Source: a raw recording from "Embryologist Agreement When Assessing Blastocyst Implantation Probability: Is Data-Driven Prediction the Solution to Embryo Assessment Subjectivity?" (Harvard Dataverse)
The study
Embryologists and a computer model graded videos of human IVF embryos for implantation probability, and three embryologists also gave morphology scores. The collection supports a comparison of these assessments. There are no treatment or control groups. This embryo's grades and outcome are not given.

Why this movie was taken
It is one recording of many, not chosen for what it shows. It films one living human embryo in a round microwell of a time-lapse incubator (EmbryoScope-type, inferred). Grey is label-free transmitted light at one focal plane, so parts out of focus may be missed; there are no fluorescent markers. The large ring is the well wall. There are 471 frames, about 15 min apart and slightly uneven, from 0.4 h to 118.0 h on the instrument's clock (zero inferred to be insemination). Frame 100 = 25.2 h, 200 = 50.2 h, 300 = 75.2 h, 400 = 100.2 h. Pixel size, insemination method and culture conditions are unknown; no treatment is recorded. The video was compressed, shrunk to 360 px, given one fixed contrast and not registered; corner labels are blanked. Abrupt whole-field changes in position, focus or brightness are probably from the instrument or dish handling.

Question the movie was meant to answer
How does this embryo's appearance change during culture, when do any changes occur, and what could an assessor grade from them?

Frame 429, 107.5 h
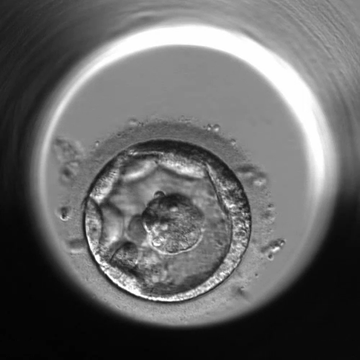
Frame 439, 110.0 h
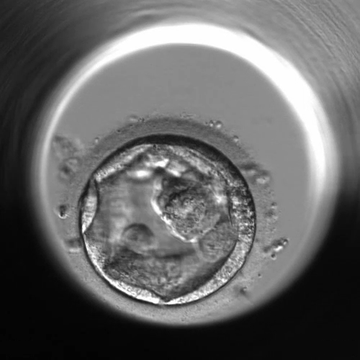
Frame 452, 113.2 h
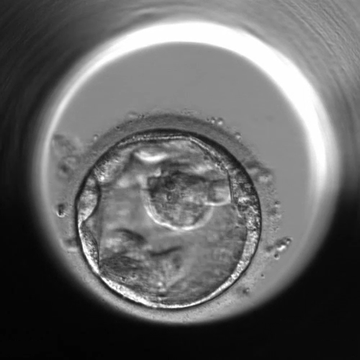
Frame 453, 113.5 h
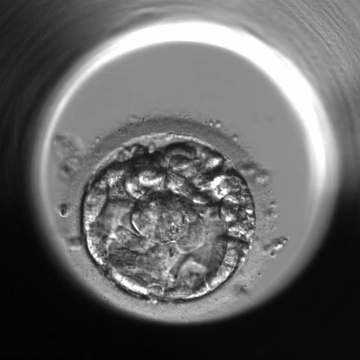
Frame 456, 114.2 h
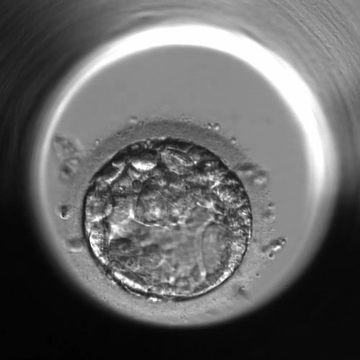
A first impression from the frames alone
The blastocyst refills about twice as fast as it first expanded over the same size range. Seen: the embryo widened by about 11% between 107.5 and 113.2 h (5.7 h). After the collapse it went from a minimum that was again close to its 107.5 h width to 2-3% above its pre-collapse width between about 114.7 and 118.0 h (3.3 h), roughly 13% wider. That is about twice the widening rate over a similar size range. The notes describe the recovery but do not compare the rates. Inference: the limit on first expansion may be the stretching zona and unspread wall, not pump capacity. A pre-stretched zona, a matured trophectoderm with more pumps or tighter junctions, or less wall leakage could each explain the gain. A measurement within one embryo removes differences between embryos.

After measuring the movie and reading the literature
Blastocyst refilled twice as fast after collapse
After one human IVF blastocyst suddenly deflated, its outline grew back through the same sizes about twice as fast as it had the first time; of three other filmed embryos, two refilled faster than at first and one more slowly, and the cause was not tested.

A human blastocyst grows by pumping fluid into its cavity and stretching its shell. This one expanded, lost part of its fluid abruptly between frames 452 and 453, and refilled. The first reader said refilling was about twice as fast as the first expansion, and proposed causes. The causes could not be tested: these films show neither pressure, leak, pump activity nor zona stiffness.

The rate difference is correct for this embryo. Outlining it in every frame gave 1.88 px/h on the first pass and 3.92 px/h on refill across the same radii (84.5-92.6 px), and a volume-rate ratio of 2.06. Circle fit, width and height gave 2.0-2.4. A separate edge tracker gave a median of 1.86 over 12 chords, and an earlier version 1.95 with some directions as low as 1.2. The well was steady; a focus drift grows around frames 466-468, after the fast rate is established. One plane was filmed, so shape change out of plane is not excluded.

It does not hold in every embryo. All three other movies contain a smaller contraction. Two refilled about 1.6 times faster than they first crossed the same sizes, but both may have had breached zonae. The third refilled more slowly, 0.7. So it is 3 of 4 events in all, and 1 of 2 without signs of a breach.

On cause, the evidence cuts several ways. A pre-stretched zona or simple loss of pressure predicts that the advantage shrinks as the embryo regains its size; the ratio stayed near 2 to the old maximum. Slow maturation fits poorly alone: the rate was falling before collapse and doubled within one to two hours after it. A resealed, relaxed wall fits best, as inference only. The first expansion here may simply have been slow: two others ran at 3.75 and 4.18 px/h by whole outline, though those outlines were imperfect and chords gave lower rates.

The dataset record says nothing of this, and the paper was not open to read. Quick recovery is known: most collapsed human blastocysts re-expand within 3 h, and a leak-and-reseal account is in print (PMC11247853). Raised flux on refilling is established in a punctured zebrafish ear vesicle (PMC6773445). What is left as new is a matched-size comparison within one human embryo, in which the gain did not fade. The search covered open papers only, and older mouse puncture work was not read.

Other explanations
Zona already stretched and softened (about 20%). For: after collapse the outline recoiled only to 83.3 px, still 12% above the about 74.5 px before expansion, so part of the stretch may be permanent, though the embryo may prop the zona open. Against: the gain should vanish near the old maximum; it does not. The drop to 1.99 px/h beyond the old maximum (frames 468-471) would fit this rival, but coincides with the focus step and cannot be read either way.

Maturing trophectoderm: more pumps, more cells (about 20%). For: first-pass volume rate rose from 0.097 to 0.199 between 104 and 111 h; the lack of fading fits a lasting change. Against: the rate then fell to 0.158 before collapse and rose to 0.29-0.43 after it, too abrupt for a smooth trend (inference).

Measurement or geometry: non-spherical shape, rotation out of plane, focus (about 10%). For: cavity and inner cell mass rearranged, one plane only. Against: outline, width, height and chords in most directions agree. Fluid trapped under the zona is already inside the outline, so re-absorbing it should not enlarge the outline.

Other or mixed causes: about 10%.

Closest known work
Nearest: PMC11247853 (opened by passages): human blastocyst collapse found by AI, with shrinkage and recovery duration; recovery about 1 h on average and most re-expand within 3 h. Same: quick recovery, leak-and-reseal account. Differs: no comparison with the same embryo's first expansion at matched size in the passages read. What is left as new is only that matched-size comparison.
PMC6773445 (opened by passages): punctured zebrafish otic vesicle refills with raised flux by pressure feedback; extends the idea to the mammalian embryo by citation. Differs: fish ear, no zona, excess decays with recovery, here it did not.
PMC8933899 (opened by passages): human blastocoel expansion rate, calculated so as to be independent of collapses.
PMC6334947 (opened by passages): thawed human blastocysts, expansion rate correlates with trophectoderm cell number; area before and after contraction recorded; no first-versus-refill comparison seen.
PMC10546075 and PMC6993169, opened by passages: collapse as a prognostic marker; no rate comparison seen.
PMC11595650 (abstract only): automated expansion and zona thinning.
Classic mouse puncture and re-expansion work (Glass 1973, listed in PMC6993169) was not read and may contain the comparison.

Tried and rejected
Automatic outlines in the other three movies jumped between inner and outer zona or hit the well wall, so their whole-outline contraction rates were discarded. Ray tracking of the main movie in a check lost the edge at frames 449-452 and was not used. The first chord tracker lost the edge in UKUR_1374 (median ratio 1.35, including negative rates) and included the long plateau in CDYK_1028 (median 3.1); in ITWO_840 it gave 0.59. It was replaced by crossing times of 10-80% of the drop, with lost tracks rejected: 1.6, 1.6 and 0.7. Slowing beyond the old maximum (1.99 px/h) is unreadable because of a focus step. Not done: cavity segmentation, zona thickness, the remaining recordings of the dataset. Cannot be done from film: pump inhibition, zona-free embryos.

